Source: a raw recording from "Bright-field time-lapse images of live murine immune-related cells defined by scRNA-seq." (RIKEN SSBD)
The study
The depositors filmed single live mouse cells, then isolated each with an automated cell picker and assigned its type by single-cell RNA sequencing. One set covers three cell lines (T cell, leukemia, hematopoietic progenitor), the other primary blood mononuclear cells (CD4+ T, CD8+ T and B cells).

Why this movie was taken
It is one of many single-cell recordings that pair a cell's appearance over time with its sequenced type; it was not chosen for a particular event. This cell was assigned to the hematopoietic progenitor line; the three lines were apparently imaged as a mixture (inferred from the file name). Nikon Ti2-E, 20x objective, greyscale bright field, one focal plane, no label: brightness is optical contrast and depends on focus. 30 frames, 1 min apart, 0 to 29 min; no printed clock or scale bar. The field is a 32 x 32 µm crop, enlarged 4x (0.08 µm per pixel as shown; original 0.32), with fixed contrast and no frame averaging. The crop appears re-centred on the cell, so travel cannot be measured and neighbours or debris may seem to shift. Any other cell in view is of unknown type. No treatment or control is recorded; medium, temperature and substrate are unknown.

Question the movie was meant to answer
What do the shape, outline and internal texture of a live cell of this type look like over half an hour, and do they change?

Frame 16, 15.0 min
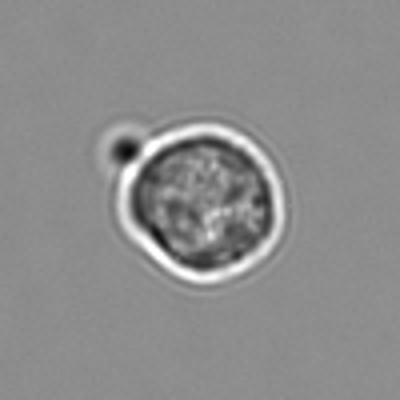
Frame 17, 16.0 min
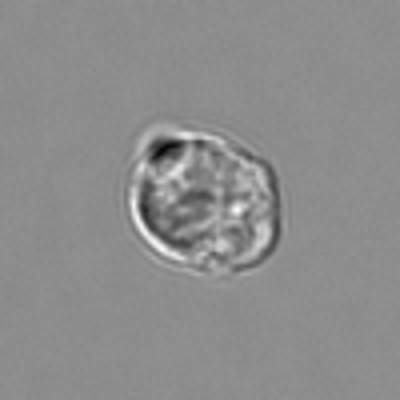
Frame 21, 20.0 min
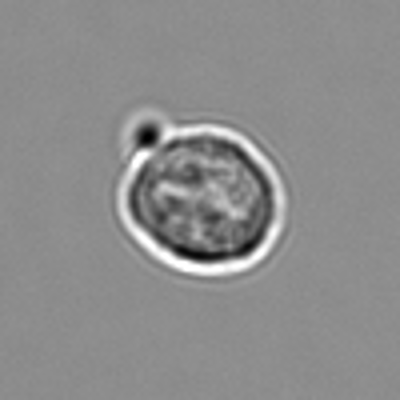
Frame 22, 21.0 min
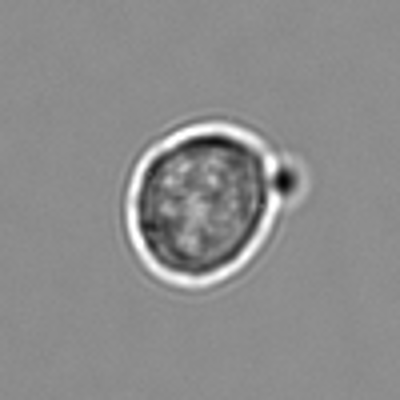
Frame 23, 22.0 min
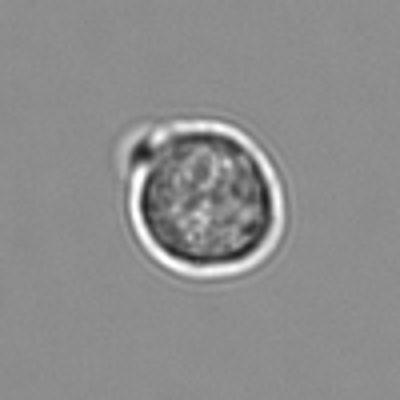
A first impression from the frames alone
Tumbling seems to slow when the cell is most deformed. The dense body moves about 15-60° per minute at 15-19 min and about 2-30° per minute at 24-28 min (by eye, shorter arc). At 8-15 and 19-24 min most steps are about 60-150°. The two slow periods contain the most irregular outlines: raised half and ragged notch at 16 min, blunt nose at 17 min, concave flank at 18 min, granular bump at 25 min and constricted lobe at 26 and 28 min. The smooth, near-round profiles at 14, 20 and 22 min fall next to large steps. The cell may switch between a loose tumbling state and a briefly adhered or polarised state in which cortical contraction deforms it and contact brakes rotation. The tapered cell at 11-12 min turned by about 115°, so the rule is not strict.

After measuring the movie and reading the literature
Rounder cell, bigger turns: one unreplicated recording
In one filmed mouse blood-progenitor cell, a small dark body on the rim moved less between minutes when the cell outline was uneven, but the one other cell that could be tested did not show this and the cause cannot be seen.

What failed or could not be tested comes first. The only other opened movie with a lasting surface landmark did not confirm the rule (0 of 1). Contact, contraction and turns faster than one minute cannot be seen. Interior texture could not establish that the dark body reports rotation of the whole cell. The claim is therefore about one cell.

This progenitor carries one dense dark body, usually on or beyond its rim, at a new angle almost every minute. The first reader noted smaller moves while the cell was misshapen, and suggested a switch between loose tumbling and brief adhesion with cortical contraction.

The step sizes are right: 18-58 deg per minute at 15-19 min and 3-35 deg at 24-28 min, against mostly 60-150 deg in the comparison windows. Separate slow phases are not established. All 29 steps fit random reorientation, have no minute-to-minute memory, and include runs that shuffling reproduces.

The link with shape is better supported than the phases. An outline outside the halo showed little but missed the plain lobe at 26 min. An inner-edge outline shows larger steps in rounder cells: rho 0.54 with all frames, 0.69 without three poorly traced ones, 0.68 without four (21 steps). After allowing for ten shape metrics p=0.013. Small steps are 7 of 11 in the less-round half and 0 of 10 in the rounder half, with one at the cut-off. Dropping both of the reader's windows leaves 0.47, p=0.039, so they are not the whole story.

Much speaks against a firm rule. The result varies with tracer setting, p reaching 0.08, and is weaker for solidity. Elongation shows nothing. Masking the body's sector removes the overall non-circularity correlation, and masked roughness falls to p=0.057 after correction. Inside the slow windows there is no correlation. The lobed cell at 12 min lies between steps of 111 and 146 deg. Projection of a nose beside the body, and focus-dependent tracing, could produce part of it; re-centring of the crop could not.

In the second testable cell, of the same line, a lasting bleb hardly moves (median 12 deg per minute). Tumbling is thus not general to the line, though steps so small make that cell a weak test.

The record is silent on rotation. The nearest result I opened, in human blood stem cells, infers rotation of round cells on densely ligated membranes and oscillatory deformation on sparser ones; rotation there was on the stickier surface. What remains new is a minute-scale, within-cell association in 1 of 2 testable cells. My judgement: real steps, a suggestive association, cause unknown. Faster imaging of several cells with a firm surface mark would decide it.

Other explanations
(1) Chance plus selection: near-random body angles at 1-min sampling (about 30%). For: steps fit uniform, no autocorrelation, long runs ordinary; frame exclusions were my choice; the circular-shift test cannot go below p of about 0.03. Against: family-wise p=0.013; all-frame result p=0.0015.
(2) Projection or edge contrast (about 20%): an uneven outline is partly a nose next to the body, seen only when the body lies in the image plane; the tracer follows edge contrast and fails in flipped-contrast frames. For: lobes sit under or beside the body at 12, 26 and 28 min; masking the body's sector removes the non-circularity correlation (0.06). Against: survives 3D bounds and partialling for rim focus and body radius; masked roughness keeps 0.58, though family-wise p=0.057.
(3) The body slides or swings on a tether, so its angle is not cell rotation (about 5% as sole cause). For: texture does not reliably turn with it. Against: real texture changes too much in a minute for that test to be strong.
Large aliased turns in the slow periods cannot be excluded under any reading.

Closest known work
Nearest: PMC5380331 (passages opened), human HSC on SDF1a membranes. On densely ligated surfaces cells stayed round and a quick decay of shape autocorrelation 'suggested that HSC underwent a rotational motion'; at wider ligand spacing they showed oscillatory deformation. Same: round with rotation, as against deforming. Different: compared between substrates, rotation inferred without a landmark, no minute-by-minute switching, and rotation on the stickier surface, which runs against a simple adhesion brake. Left as new: only the within-cell, minute-scale association, in 1 cell.
PMC6045678 (passages opened): couples deformation to translation in HSC; rotation rate against shape not in the passages read.
PMC4328143 (passages opened): contractility switches zebrafish progenitors to a polarised bleb state, also in suspension; no tumbling measure in the passages read.

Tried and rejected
Outer-halo outline: missed the 26-min lobe, so its weak result is not a valid negative. Iso-contour outline: too few closed outlines. Texture registration: recovered a synthetic turn (NCC 0.99, 36 for 37 deg), but real consecutive frames scored like distant ones (0.23 v 0.22); apparent agreement in slow windows ran from 0/8 to 4/8 with radius and mask. Frames 0-8, not used by the reader: rho 0.70 but n=5, p=0.14. First bleb detector in plate9_46 mislocated the bleb and was replaced.
Raw-data processing: re-centring cannot make the angle pattern, since angle is taken about each outline's own centre. No averaging or dropped frames. Bicubic enlargement limits fine roughness. Single-plane projection, focus change and 1-min sampling could contribute and are not excluded.
Correction to my first draft: I said the signal rested on about two episodes; a check shows it persists, weaker, without them. I also gave 'eight searches' without separating the two source-paper searches.

